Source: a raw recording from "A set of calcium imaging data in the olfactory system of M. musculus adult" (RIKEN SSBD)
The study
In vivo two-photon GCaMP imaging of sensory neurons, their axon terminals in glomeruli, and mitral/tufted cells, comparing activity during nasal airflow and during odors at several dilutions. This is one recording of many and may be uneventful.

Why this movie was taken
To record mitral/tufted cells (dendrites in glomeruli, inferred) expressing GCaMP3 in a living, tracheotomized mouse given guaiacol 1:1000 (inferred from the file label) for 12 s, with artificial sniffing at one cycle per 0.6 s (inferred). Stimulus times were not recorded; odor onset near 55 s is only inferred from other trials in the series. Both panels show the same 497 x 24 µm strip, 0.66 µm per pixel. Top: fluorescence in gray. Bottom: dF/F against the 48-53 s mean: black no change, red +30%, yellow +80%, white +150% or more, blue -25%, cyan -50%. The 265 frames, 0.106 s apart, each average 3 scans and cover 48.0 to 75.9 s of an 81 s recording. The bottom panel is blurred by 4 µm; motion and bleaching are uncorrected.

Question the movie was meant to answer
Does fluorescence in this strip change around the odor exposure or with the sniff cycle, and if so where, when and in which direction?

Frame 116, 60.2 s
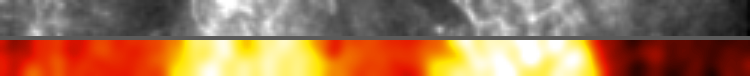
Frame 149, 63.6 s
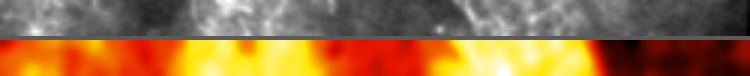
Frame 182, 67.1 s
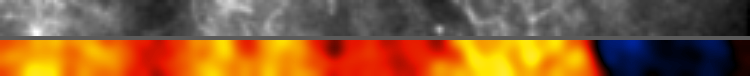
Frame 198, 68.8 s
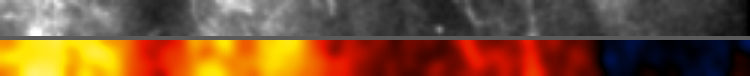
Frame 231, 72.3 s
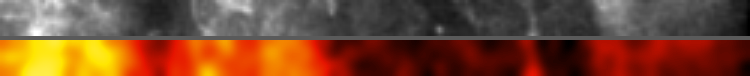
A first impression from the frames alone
The after-response may be a second, two-lobed component already present in the troughs of the odor response. Frames: at sniff peaks during odor this group fills its width with broadly high dF/F, brightest in its half nearer the late group. At troughs (57.5, 59.9, 62.3, 67.1 s) two narrower lobes stand out with a weaker gap between them. After odor (68.7-72.6 s) a similar two-lobed pattern remains, narrower than the peak footprint, and the lobe nearer the mid-strip patch is often as strong or stronger. The notes report that the group's ripple is nearly opposite in phase after odor. Inference: two sets of dendrites, or two inputs, may overlap. One is fast, sniff-locked and ends with the odor; the other is slow and peaks at the opposite phase, like the late group. Odor offset would then partly unmask and partly boost the second, rather than make one population reverse its timing. The dip to about +30% before the climb to +80% shows that unmasking alone is not enough.

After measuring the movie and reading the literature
After-odor glow: trough lobes are not special
A patch of mouse smell-bulb tissue lights up again after an odor ends, but the two bright lobes seen then are also there at the peak of each sniff response, so they do not by themselves reveal a hidden second group of dendrites, although a weak or overlapping one cannot be ruled out.

The proposed test came out against the idea in its simple form, and a fairer test left it undecided. Across four guaiacol trials of one field, the trough map predicts the after-response no better than the peak map does (0 of 4).

What is seen: a strongly driven patch of mitral/tufted dendrites follows each sniff during odor, dips at offset and climbs again, with its sniff ripple displaced by 140-146 degrees (4 of 4). The two lobes exist, but also at sniff peaks and in the swing. The trough gap is slightly deeper than at peak; the after gap is as shallow as at peak and the footprint no narrower. A bright resting structure and the color steps exaggerate the gap.

Two tests bear on a hidden component. First, what is particular to troughs barely resembles what is particular to the after-response (r 0.02-0.17); planting the measured after map at a quarter of trough level gives 0.61-0.69. Second, and against my reading, the peak map includes the floor beneath it. With the swing map removed, trough and after maps remain related (r 0.62-0.72, against 0.21-0.32 in simulations with nothing planted; 4 of 4). A sustained floor with its own spatial pattern is therefore present and partly resembles the after-response. Yet the right-hand group, which does not re-rise, shows the same relation (0.53-0.75, 4 of 4), so indicator decay, neuropil or out-of-focus light may cause it. Swing and after maps also leave 17-21% of the trough pattern unexplained, so a third pattern could hide a weak link.

Phase does not decide it. Every pixel in the group shifts by more than 90 degrees after odor, but uniform phase during odor is also what a realistic mixture gives. I withdraw it as a refutation. The reversal of the whole group is seen; whether one population or several finely mixed ones reverse is untested.

The reader was right that the side nearer the mid patch gains relative weight after odor. The residual repeats across trials (r 0.80-0.92), is not in-plane motion and does not follow adaptation during the odor. Sister dendrites with different weights would fit; a depth shift is not excluded.

The best account (inference) is one largely shared dendritic pattern whose drive and timing change at offset. A separate sustained component carried into the after-response stays possible, at 20-25%. Averaging, the narrow strip and a single plane could blend two populations but do not create the re-rise. The nearest opened paper, PMC8059884, reports prolonged glutamate signals after offset; the re-rise with changed sniff timing is what may be new. The likely source paper was not available.

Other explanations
1. Slow component present in troughs and carried into the after-response (first reader): about 20-25%. For: partial correlations above. Against: trough never beats peak on dF (0 of 4), residual link near zero, same partial correlation in the comparison group. Its two-lobed shape and antiphase during odor have no support.
2. Generic sustained floor (slow indicator decay, neuropil or out-of-focus light) shared by all driven groups: about 50% as cause of the partial correlation. For: seen in the right group too, 4 of 4. Not tested directly.
3. Sister dendrites with different after-response weights: about 40% as an addition. For: after-minus-peak residual repeats across 4 trials (r 0.80-0.92). Against: left and right fluctuate together (r about 0.99); NMF parts both carry odor and after signal.
4. Signal from neighbors: a small share possible. In main, after-odor phase is 45-50 deg against 110 deg in the late group.
5. Axial shift: about 10% for the residual. In-plane shift is at most 0.1 native px; depth is untested.

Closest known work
Nearest opened: PMC8059884 (passages). Glutamate signals on mitral/tufted dendrites include prolonged increases returning slowly to baseline after odor offset. Same: lasting response. Differs: glutamate sensor, and no dip with re-rise, phase change or map inside a glomerulus in the passages read; those remain as possibly new here.
- PMC5890244 (opened, passages): sister mitral/tufted cells of one glomerulus differ in time course. Differs: spikes, awake, during odor.
- PMC6597857 (opened, passages): mitral responses outlast sensory input within an inhalation; not seconds after odor.
- PMC7378796 (opened, passages): sniff-locked calcium signals.
- PMC6397952 (opened, passages): ON/OFF-like responses to concentration steps.
- PMC3761593, Patterson 2013 (tried, unavailable): title reports an odor afterimage; content untested.
- PMC10957668, PMC8474650 (opened, no match).

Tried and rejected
- Uniform odor phase (pixel SD 4.5-5.1 deg) as a refutation: withdrawn. Planting a realistic antiphase component gives SD 0.5-1.3 deg, so the test cannot see it. The first, easier control used a slow map unlike the fast one and overstated power.
- Simple correlations: on dF peak beats trough 4 of 4. On dF/F within the group trough is ahead in main (0.895 vs 0.887), tied in 16, behind in 20 and 19. On dF/(F0+20), trough is ahead in main only (0.847 vs 0.843).
- Two-part NMF: no fast/slow split (temporal r 0.90-0.96).
- Adaptation during odor as cause of the after residual: not supported (r -0.13, -0.07, -0.06, 0.24).
- Processing: light smoothing, gamma, 8-bit clipping and an unknown black point affect dF/F and the bright structure; masking near-saturated pixels and edge rows keeps peak ahead of trough, 4 of 4. Averaging 3 scans at about 5.7 frames per sniff mixes swing into troughs. The 24 um strip and single plane can blend overlapping dendrites. The 48-75.9 s excerpt cuts the end of the after-response. None explains the re-rise, seen 4 of 4. No duplicate frames in main.
- Cannot be run: sparse labelling, depth stack, full-field or raw scans.

